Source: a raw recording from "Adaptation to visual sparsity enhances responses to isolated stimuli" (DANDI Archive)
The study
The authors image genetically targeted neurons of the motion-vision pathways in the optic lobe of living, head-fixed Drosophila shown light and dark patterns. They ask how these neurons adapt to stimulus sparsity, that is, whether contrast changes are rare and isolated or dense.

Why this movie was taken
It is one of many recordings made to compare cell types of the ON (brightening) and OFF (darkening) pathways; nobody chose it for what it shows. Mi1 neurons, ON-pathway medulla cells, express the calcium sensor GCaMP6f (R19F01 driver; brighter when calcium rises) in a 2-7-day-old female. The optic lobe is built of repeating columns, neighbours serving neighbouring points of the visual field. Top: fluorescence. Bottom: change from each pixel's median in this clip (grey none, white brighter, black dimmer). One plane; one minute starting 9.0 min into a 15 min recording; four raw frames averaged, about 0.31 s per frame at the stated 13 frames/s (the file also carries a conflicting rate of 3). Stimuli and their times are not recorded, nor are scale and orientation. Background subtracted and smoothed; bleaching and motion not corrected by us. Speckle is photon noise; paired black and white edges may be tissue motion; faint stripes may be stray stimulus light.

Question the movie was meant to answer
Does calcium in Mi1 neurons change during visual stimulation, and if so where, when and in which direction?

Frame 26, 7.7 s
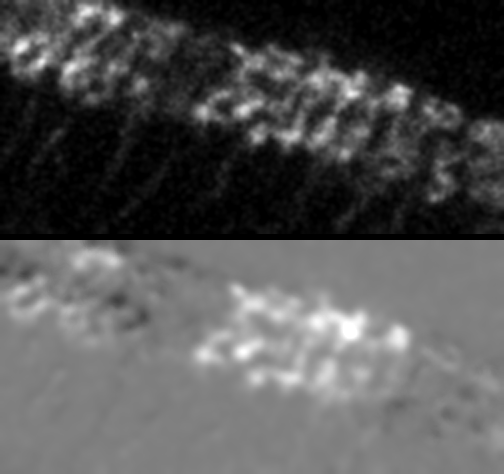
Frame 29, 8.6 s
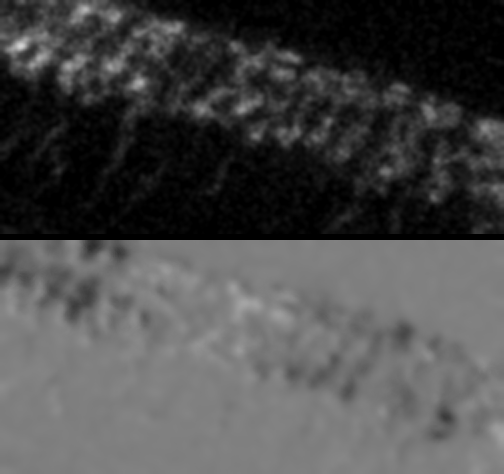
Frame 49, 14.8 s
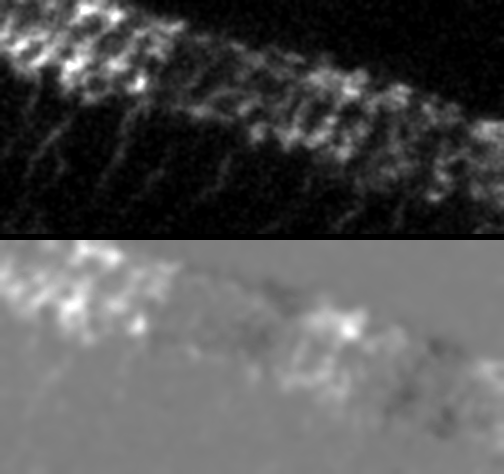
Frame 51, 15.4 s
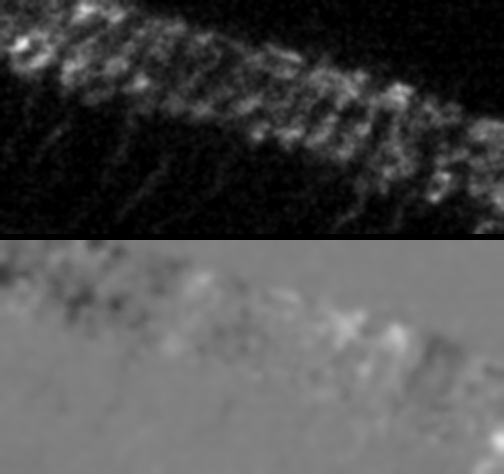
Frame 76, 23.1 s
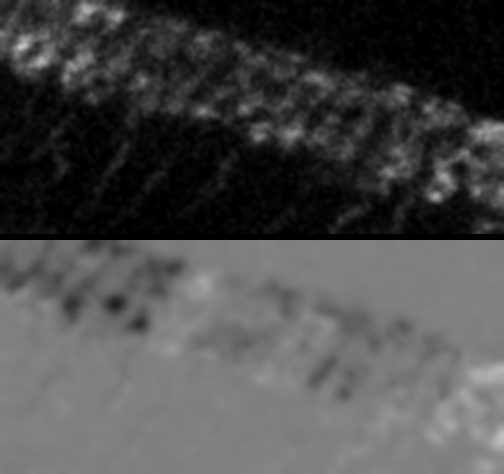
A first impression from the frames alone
The active patches keep reusing the same borders, so the array splits into a few fixed segments. Seen: the bright end rises or falls up to the same sharp border at 3.4, 14.8, 16.9, 23.4, 24.3, 44.6, 49.5 and 53.5 s. The middle-to-far run ends at about the same columns at 7.7, 11.7, 15.1, 23.4 and 52.6 s. A set just past the gap acts alone at 49.2-49.5 s and again at 54.5 s. The notes call this a patchwork but do not say that its tiles repeat. Inference: a stimulus of fixed bars or tiles projected on the map is likeliest, which would allow the stimulus sequence to be partly recovered from the calcium. Fixed circuit domains would be more surprising.

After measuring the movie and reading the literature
Fly visual columns switch in fixed groups
In one minute from one fly, neighbouring light-sensitive columns brightened and dimmed in groups, and 4 of the 15 gaps between columns acted as hard boundaries that stayed put, most likely because the displayed pattern was drawn at fixed places on a screen, which we could not check.

Three tests that would settle the cause cannot be run here: comparison with the stimulus file, shifted bars in the same fly, and the other 14 minutes. What follows describes one minute in one fly.

Mi1 cells are columnar, each serving one point of the visual field (established knowledge). The first reader noticed that active patches keep stopping at the same places. That is true for a few places. I cut the layer into 16 column-like units. At 4 of the 15 gaps between them, neighbours are poorly correlated (0.34, 0.09, 0.54, 0.67, against 0.77-0.97 at the other 11). The pattern of strong and weak gaps is alike in both halves of the minute (r=0.84), survives motion regression (0.86), and is sharper still in frame-to-frame changes (halves r=0.91), so slow drift is not its source. Borders learned from the first half predict the second better than all 70 control data sets with wandering borders. The reader's bright-end border is present in 8 of 8 listed events and the far edge of the middle run in 5 of 5.

Other parts fail. The near edge of the middle run takes at least three positions. The event at 54.5 s does not repeat the one at 49.5 s. The middle run is a gradient. So there are four hard breaks with soft structure between them, not a full set of tiles. Part of the weak correlation at the first two gaps reflects the dimness of the unit between them (corrected 0.66 and 0.29).

The likeliest cause, by inference, is a display whose elements keep fixed positions. Several facts sit badly with it: groups of unequal width, ends that change slowly (3.1 s) beside a fast middle (0.6 s), and borders sharper than a 16-degree Mi1 filter reported elsewhere would suggest. Ends that look past the screen, or a fold in the section, could explain some of this. Bright-end sharpness also varies with its signal (r=-0.66), so a focal contribution there is not excluded.

Sharp blocks are plain in 1 of 5 other movies. A calibrated test finds weak stable structure in 5 of 5 with eight segments, but it is inconsistent for Mi1 with six and may be anatomy in L3. Nothing calls for fixed circuit domains: the units past the gap act with the middle at some times and alone at others.

The source paper could not be opened; its abstract does not mention this. Fixed bars are standard stimuli for these cells. I rate this a real but mostly ordinary regularity, useful for aligning the recording with its stimulus file.

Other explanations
1. Screen edge, about 20%: the slow ends look partly or wholly past the display. For: ends slow, middle fast; bright end correlates more with the far group (0.40) than with the middle (0.24); PMC8371135 attributes sign-inverted cells to off-screen fields. Against: large bright-end changes (-0.77 to +0.94); geometry unknown.
2. Chance stimulus sequence in one minute, plus the fact that edges must fall on column gaps because each cell is uniform, about 10%. Against: the same 4 gaps in both halves.
3. Anatomy of the section (a fold, skipped columns, a jump in the map at the dim column) or a focus/motion artefact, about 10%. For: the two hardest gaps flank the dim unit; bright-end sharpness r=-0.66 with signal. Against: borders persist after motion regression and are harder in frame-to-frame changes; the borders at 237 and 262 are not at a dim unit.
4. Fixed circuit domains or shared feedback, about 5%. For: sharpness. Against: units past the gap act with the middle in frames 26 and 77 and alone in 161-162; nothing shows that borders survive a change of stimulus.

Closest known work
Nearest opened: PMC13211874 (passages). Mi1 GCaMP6f under ternary noise of 12 bars, 5 x 60 degrees, changing at 20 Hz; control Mi1 FWHM 16.4 degrees (59 cells). Same: cell type, indicator, local responses. Differs: in the passages read, cells are aligned and averaged; no map of activity borders. What is left as new is only the border map of one minute in one fly.
PMC8371135 (opened by passages): Tm cells under 5-degree bars and ternary noise on a 60-degree screen, with off-screen cells noted. Same: local fields. Differs: OFF-pathway Tm cells.
PMC6079023 (not opened; opening): Mi1 imaging under optogenetic drive of L1, not patterns.

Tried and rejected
Regular tile lattice: border spacings vary from about 9 to 33 u (a check minima), so no bar width is claimed. Motion as the cause: regressed out, unchanged. Slow drift as the cause: borders harder in frame differences. Stray light: background SD 0.8. Random-border p-values: dropped, as wandering controls pass too often. Recovering the stimulus sequence: impossible without stimulus files. Could processing have made it? Smoothing (1 px) and enlargement blur borders, not create them; four-frame averaging (0.31 s) hides faster events and could merge successive patches into one, but cannot select the same gaps repeatedly; the one-minute excerpt cannot show long-term stability; the median-difference panel was not used for the measurements. Two scripts gave an error or NaN and the affected numbers were recomputed.

